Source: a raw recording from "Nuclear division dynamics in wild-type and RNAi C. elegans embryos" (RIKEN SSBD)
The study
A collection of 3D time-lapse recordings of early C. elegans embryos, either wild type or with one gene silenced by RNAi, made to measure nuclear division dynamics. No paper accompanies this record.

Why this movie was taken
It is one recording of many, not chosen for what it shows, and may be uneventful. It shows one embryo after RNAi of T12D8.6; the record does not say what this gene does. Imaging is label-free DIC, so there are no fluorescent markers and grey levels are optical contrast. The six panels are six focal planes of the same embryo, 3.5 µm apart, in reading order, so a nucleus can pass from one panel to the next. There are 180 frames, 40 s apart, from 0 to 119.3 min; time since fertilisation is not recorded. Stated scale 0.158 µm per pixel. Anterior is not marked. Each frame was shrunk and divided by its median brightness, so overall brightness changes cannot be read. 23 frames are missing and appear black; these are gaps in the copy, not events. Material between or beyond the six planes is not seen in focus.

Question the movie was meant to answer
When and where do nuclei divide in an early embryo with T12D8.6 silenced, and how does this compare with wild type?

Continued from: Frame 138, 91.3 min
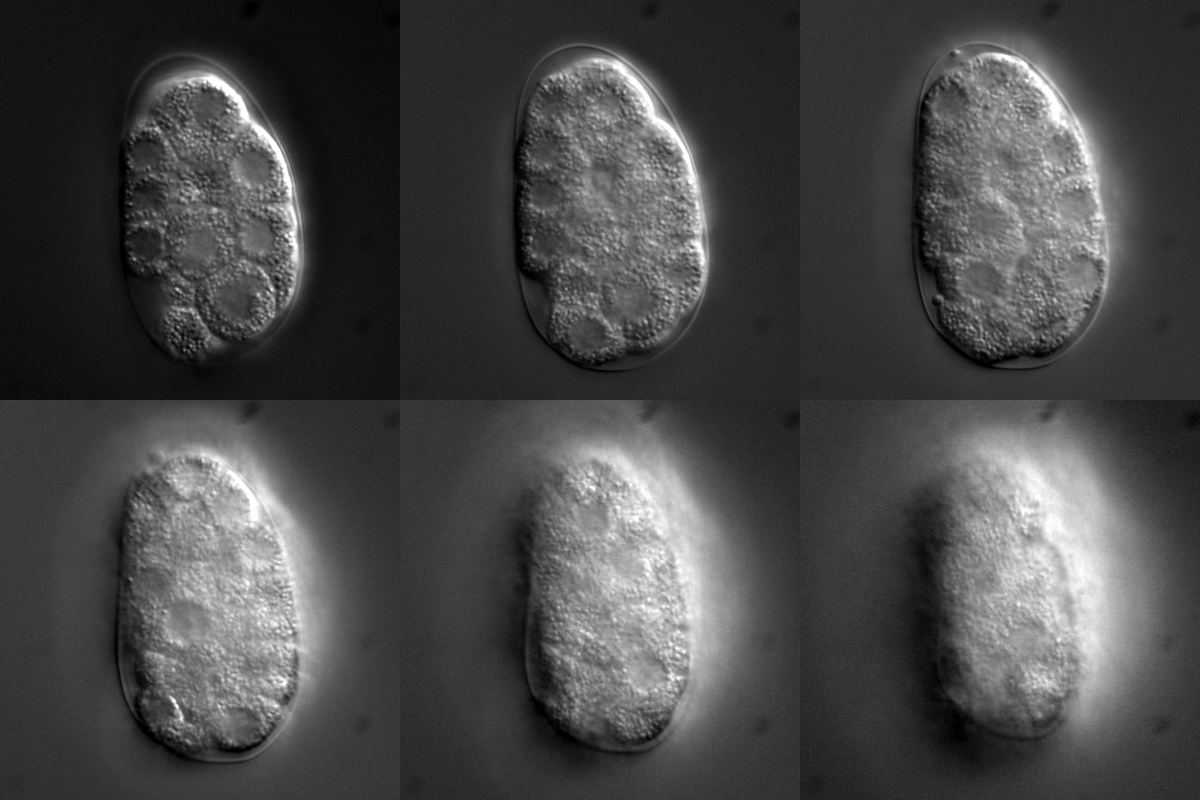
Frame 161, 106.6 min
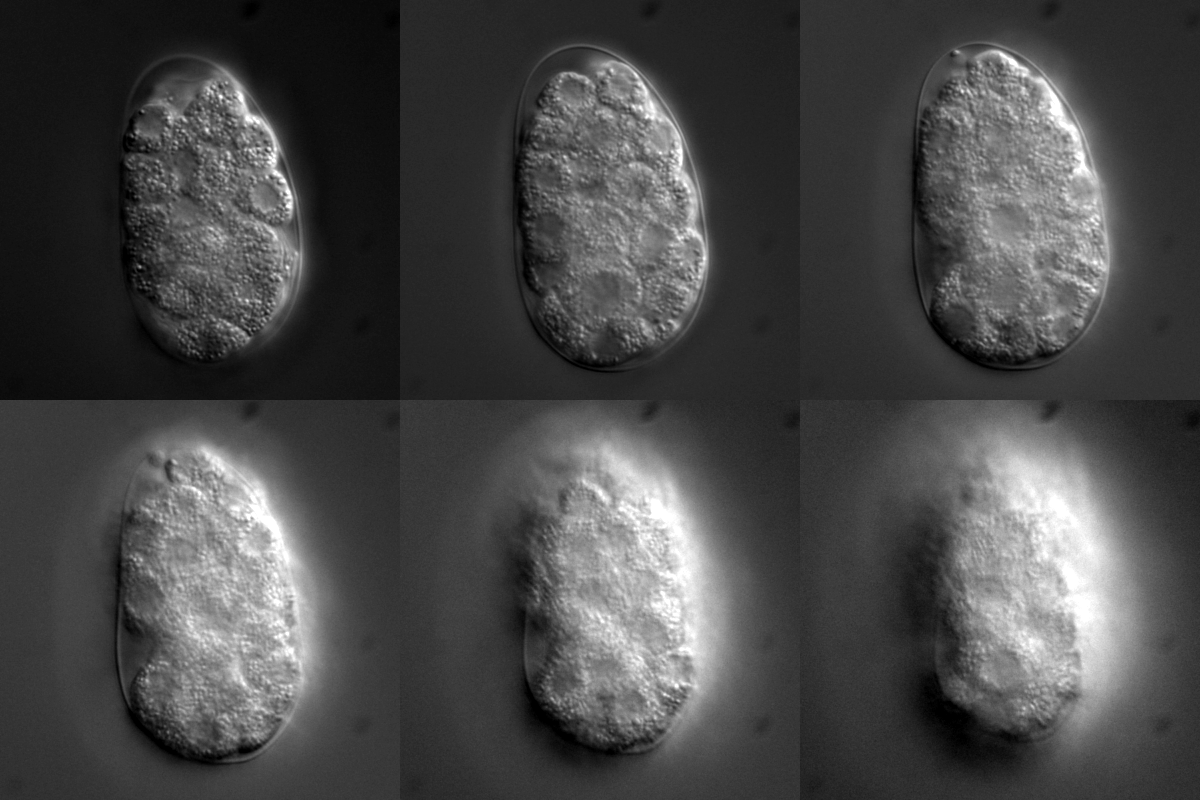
The AB lineage goes through another near-synchronous mitosis while E's two daughters sink to the centre of the embryo, which probably now has more than forty cells. AB surface nuclei stay large until 98.6 min as the anterior cells round up and bulge into the space under the shell. Most near-plane discs are lost by 101.3 min, the last by about 103 min; small cells separated by a notch appear at the anterior pole, and compact nuclei have re-formed there and along the flank by 106.6 min. This comes about 26–27 min after the last envelope breakdown, against 19 min before; two wild-type embryos take about 23–26 min.

Both E daughters move inward. Their nuclei, about 10–12 µm from the ventral shell at 91–92 min, lie 13–16 µm from it by 106.0 min in an embryo about 30 µm wide, and the anterior one has risen from the fourth plane to the third. This fits gastrulation, which in wild type depends on apical NMY-2 (PMC3583717), and suggests that cortical contractility still serves morphogenesis. Whether neighbours have sealed over them cannot be seen. Neither has divided, as expected for ingressing endoderm.

The two large near-plane nuclei, central and posterior, are lost by about 94.0 min, some 24 min after C divided, so they are probably C's daughters.

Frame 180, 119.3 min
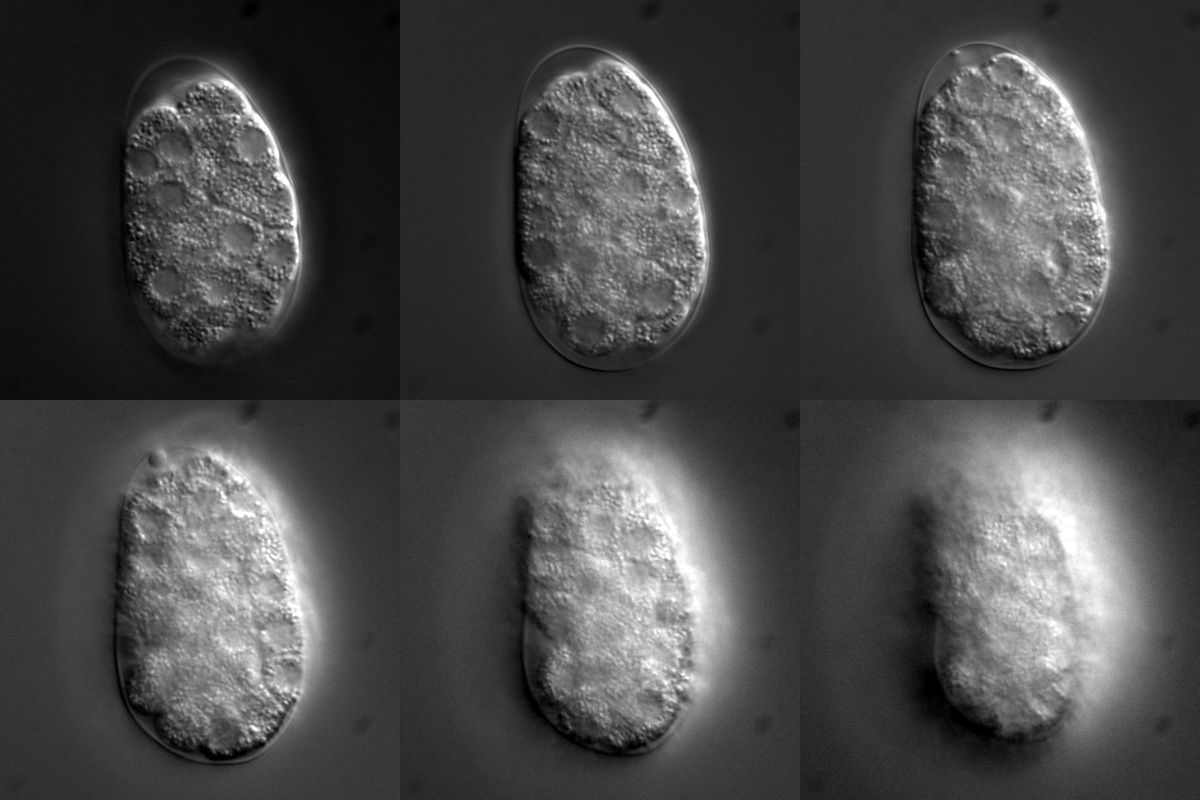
E's daughters divide deep inside the embryo while the AB lineage returns to interphase. The anterior one's nucleus, at the centre of the third plane, is lost by about 108.6 min, and the posterior one's, in the second plane, by about 110.0 min. That is roughly 44–46 min after E's own envelope breakdown, near the 40–42 min reported for wild-type E daughters (PMC4152275), and it follows their move to the interior. The wild-type order of ingression before division is therefore kept, although complete covering by neighbours cannot be judged.

Compact AB nuclei become clearer and larger from 110.6 min, probably through nuclear import and DNA replication, and about eight smooth discs occupy the nearest plane by 119.3 min. The rounded cells flatten together and the anterior notch shallows as mitotic cortical tension probably falls. No new AB round is visible about 18 min after the last envelope breakdown, as expected with lengthening cycles.

Two other nuclei, at the posterior edge of the third plane and along the flank of the fourth, stay clear until about 111–112 min but are gone by 115.3 min. They may belong to P3 or MS descendants, although movement out of focus is possible. Repeated furrowing, preserved division order and inward movement of the endoderm reveal no gross defect, which does not exclude incomplete knockdown or a later requirement.

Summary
A C. elegans zygote turns polarity into cells of different sizes, division timings and positions. Here the pronuclei begin at opposite ends while a deep pseudocleavage furrow constricts the cell. They meet in the posterior half at about 6–6.7 min as the furrow collapses, then centre and rotate by about 8.7 min. First cytokinesis, under way at 12.7 min, gives a large AB and smaller P1. AB loses its nucleus at about 25.3 min, and P1 follows within about 2 min. AB's spindle elongates and skews, probably through confinement by the shell, chiral cortical flow or both, setting up the four-cell arrangement by 29.3 min. ABa and ABp divide near 40 min, EMS near 44–46 min and P2 near 49 min. Further AB-lineage mitoses follow at about 56, 75 and 101 min. Between them MS divides near 64 min, E near 67 min, C near 70 min and P3 probably near 75 min. E's two daughters then move from beneath the ventral surface to the embryo's centre, probably gastrulation, and divide there at about 108–110 min. Mitotic cells round up and later flatten together, probably as cortical tension rises and falls. By 119.3 min the embryo probably has more than forty cells, and many surface nuclei are in interphase.

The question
The movie answers this partly. Early divisions keep the wild-type order: AB before P1, then ABa/ABp, EMS and P2 (38.7–50.7 min). First division is lengthwise and unequal, AB's spindle starts crosswise, and EMS divides lengthwise. AB-lineage nuclei disappear at intervals of about 14–15, 16, 19 and 26–27 min. Two wild-type embryos from the same collection give about 14–15, 14–15, 17–19 and 23–26 min, so this embryo matches them at first and then runs equal or a few minutes slower. A second embryo with the same gene silenced divides in the same early order but appears slower still, with AB rounds very roughly 18–23 min apart. Temperature is not recorded, so slowing cannot be assigned to the knockdown. The E daughters' long cycle, about 45 min here against 40–42 min in wild type (PMC4152275), and their ingression also look normal. After about 59 min, blur, missing frames and crowding leave many other identities uncertain. Knockdown was not measured, so I see no gross defect but cannot exclude subtle ones or show that T12D8.6 is dispensable.

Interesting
1. Contractility persists. The deep pseudocleavage furrow (0.0 min), repeated furrowing and inward movement of E's daughters (76–106 min) are surprising if T12D8.6 is mlc-5, as I recall. MLC-5 is described as an essential light chain of non-muscle myosin (PMC6857588), and almost all early cells fail cytokinesis when NMY-2 is inactivated (PMC11536048). Knockdown may be incomplete, maternal protein may persist, or early divisions may need little of it. Persistence is clear, its cause is not. Tagging the endogenous protein and measuring depletion alongside cortical flow would separate these.

2. AB cycles lengthen while near-synchrony is kept, and E's daughters nearly stop. Smaller cells or limiting replication factors could slow AB cycles through the checkpoint; in wild type WEE-1.1 delays E's daughters (PMC4152275). The timings are fairly secure, the mechanism in this embryo a guess. Tracking histone and PCNA reporters with chk-1 silenced, wee-1.1 mutated or cell size altered would test it.

3. The anterior space under the shell repeatedly opens and closes (open at 42.7, largely filled by 59.3, open again by 119.3 min), as cells repack. Mitotic tension or partial rolling could cause this; I am moderately sure of the movement, unsure of the cause. Membrane and myosin reporters, 3D tracking and shell removal would distinguish them.

